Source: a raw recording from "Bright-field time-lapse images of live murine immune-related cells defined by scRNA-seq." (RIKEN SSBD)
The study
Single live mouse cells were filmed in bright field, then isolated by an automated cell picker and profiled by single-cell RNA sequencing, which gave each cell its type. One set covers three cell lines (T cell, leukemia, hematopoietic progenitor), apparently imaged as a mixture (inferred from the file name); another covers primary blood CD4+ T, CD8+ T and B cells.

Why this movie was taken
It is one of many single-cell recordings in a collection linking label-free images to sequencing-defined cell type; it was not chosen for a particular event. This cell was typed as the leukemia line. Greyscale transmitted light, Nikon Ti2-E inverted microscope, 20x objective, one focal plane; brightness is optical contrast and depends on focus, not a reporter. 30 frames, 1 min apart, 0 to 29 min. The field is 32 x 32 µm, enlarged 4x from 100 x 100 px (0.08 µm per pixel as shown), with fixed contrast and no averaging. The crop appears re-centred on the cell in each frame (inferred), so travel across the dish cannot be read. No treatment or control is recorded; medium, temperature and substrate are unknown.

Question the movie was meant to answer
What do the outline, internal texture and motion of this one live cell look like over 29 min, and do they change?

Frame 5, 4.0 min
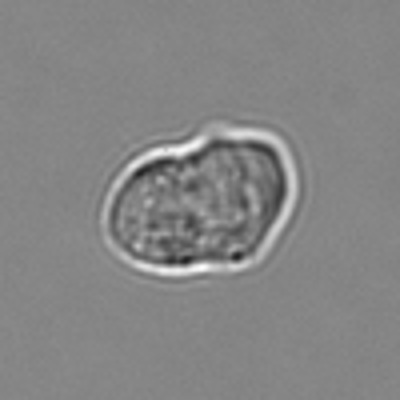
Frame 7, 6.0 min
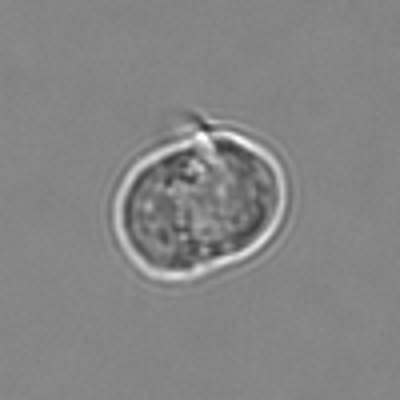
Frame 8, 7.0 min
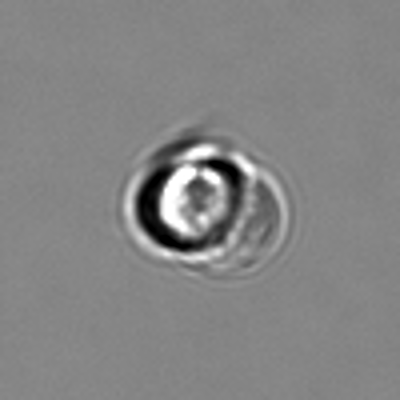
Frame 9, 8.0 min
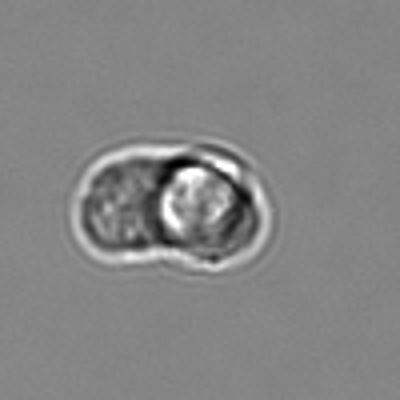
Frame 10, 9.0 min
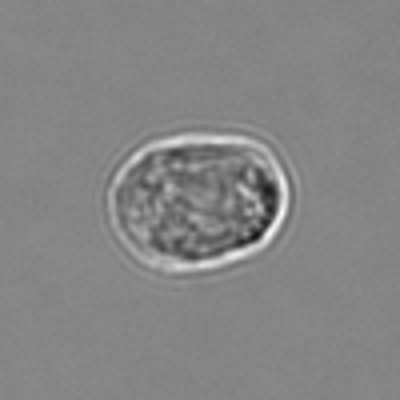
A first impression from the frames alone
A transient lens-like state that moves across the cell's footprint and vanishes within two minutes. Seen: at 7 min the footprint shrinks by about a fifth and a disc about 9 µm across shows a thick dark rim and bright centre. At 8 min the disc lies about 4 µm nearer the former crescent, with flat mottled cytoplasm where it had been, and by 9 min it is gone. No other frame shows such contrast. Inference: the cell may be performing its lobe-and-neck shape change along the optical axis, with a lobe raised over the body acting as a lens and then laid down. The hourglass at 13-18 min would be the same act seen from the side. If so, the 6-11 min 'stall' is an attempted step upward, and in-plane tracking misses part of the cell's motility. Alternatives are a cell tipped on end, a global contraction with a bleb, or a focus jump added to a shape change.

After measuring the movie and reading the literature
A leukemia cell briefly rears off the dish
In one filmed mouse leukemia cell, part of the body turned into a bright lens-like disc for about two minutes, most likely because it rose several micrometres above the rest of the cell and then settled, although its height was never measured.

What cannot be tested comes first: there is no height measurement, no neighbour in view and one frame per minute. Rearing is an inference.

Seen: in one crawling mouse leukemia cell, at 7 and 8 min, part of the body becomes a bright disc with a thick dark rim; by 9 min it is gone. These two frames of 30 alone pass a strict disc test. The outline shrinks by 18-23% at 7 min, then recovers, already at 8 min while the disc persists.

Two artefacts were checked. A focus jump alone would alter the whole cell, as whole-cell dark rims in a T cell show. Here the crescent and lobe keep the ordinary halo. Re-centring hid the motion: the disc stays at the crop centre, but background texture shows the crop going out 3.5 um and back 2.8 um. The disc moved 3.5-4.1 um while the cell ended 0.4 um from where it began. Frames are single planes without averaging; clipping exaggerates frame 8.

Simulations with a fixed focal plane favour height. Rounding in place fails, a flush bump gives a weak narrow ring, and a sphere raised on a foot gives a broad dark ring with a bright halo outside it, as seen. The focus sign means higher on an inverted microscope. Yet an upright column also gives a dark rim and bright core, and a modest lift overlaps with a bump. Optics cannot distinguish rearing from tipping on end, and its constants were assumed.

Repeats are weak. The full sequence occurs in 0 of 5 other movies. One of three other leukemia cells has a similar mixed-focus disc (plate9_18, frame 5), but its footprint dips only 7-9%, it lasts one frame, and the cell was travelling. The lens look is not specific: the T cell plate9_41 passes the ring test in 24 of 30 frames. What distinguishes this event is the disc beside normally focused cytoplasm.

Raised material of the same cell remains the best reading, about 70%. A second object passing over explains frame 9 but not the lost area in frame 8. Active stepping against passive tilting, and the link with the later hourglass, are untested.

No source paper was found. The nearest opened work describes Dictyostelium cells held by the tail and waving freely; immune cells leaving focus is a recognised nuisance. What remains is one modest example in a mouse leukemia line and a caution that crops and trackers can follow such a disc.

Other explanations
1. Whole-field focus jump as the only cause: about 3%. It would give a whole-cell dark rim as in the T cell; here crescent and lobe keep normal halos. A small jump added to a shape change is not excluded.
2. A second cell or debris passing over: about 12%. For: in frame 9 the disc lies inside an outline of normal area. Against: an added object cannot shrink the footprint in frame 8, and nothing is visible before or after.
3. Local dome or large bleb without lifting: about 12%. A flush bump gives only a weak, narrow ring in simulation, but a taller dome merges with the main explanation.
4. Division, death or vacuole: about 3%. Ordinary texture and motility return and last to 29 min.
Within the main explanation: active rearing, tipping on end, or passive tilting by flow or stage movement of a weakly attached cell cannot be separated at 1-min intervals. The claim that the 13-18 min hourglass is the same act from the side is untested.

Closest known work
Nearest, PMC3212573 (opened at passages): Dictyostelium cells attached only by the tail while the rest moves freely in suspension, sometimes 'waving', about 5-10% of wild-type cells, judged from focus. Same: part held, part off the surface. Differs: amoeba; no lens-like transient in the passage read.
PMC11520405 (opened at passages): migrating immune cells leave focus in label-free time-lapse, some images only partly out of focus, causing segmentation errors. Same practical effect; differs in phase contrast, nanowells, no single-cell lobe event.
PMC9763939 (opened at passages): amoeboid B-leukemia lines confined under agarose because they adhere weakly; no rearing in the passages read.
PMC7010256 (not opened; abstract): polarised CLL cells with uropods.
Left as new: only the example itself, a two-frame mixed-focus event in a mouse leukemia line, and that the depositors' crop followed it.

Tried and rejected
Global focus change as sole cause: rejected by mixed focus in single frames. Disc shift as mere re-centring: rejected by background registration with closure. In-place rounding: rejected by simulation. Calling the lens look specific to rearing: rejected, since plate9_41 passes the ring test in 24 of 30 frames. Counting plate9_18 as a full repeat: rejected (dip 7-9%, moving uropod, one frame). Dark-band percentages are unspecific. An automatic disc segmentation crashed and was replaced by ring fitting. Neighbour focus could not be checked.
Could processing have made it? Frames are single planes, neither projected nor averaged. 4x enlargement cannot create a 9 um disc; clipping exaggerates frame 8; cropping made the disc look stationary. Any flattening by the depositors is unknown and may alter core and rim brightness, but not in two frames only.

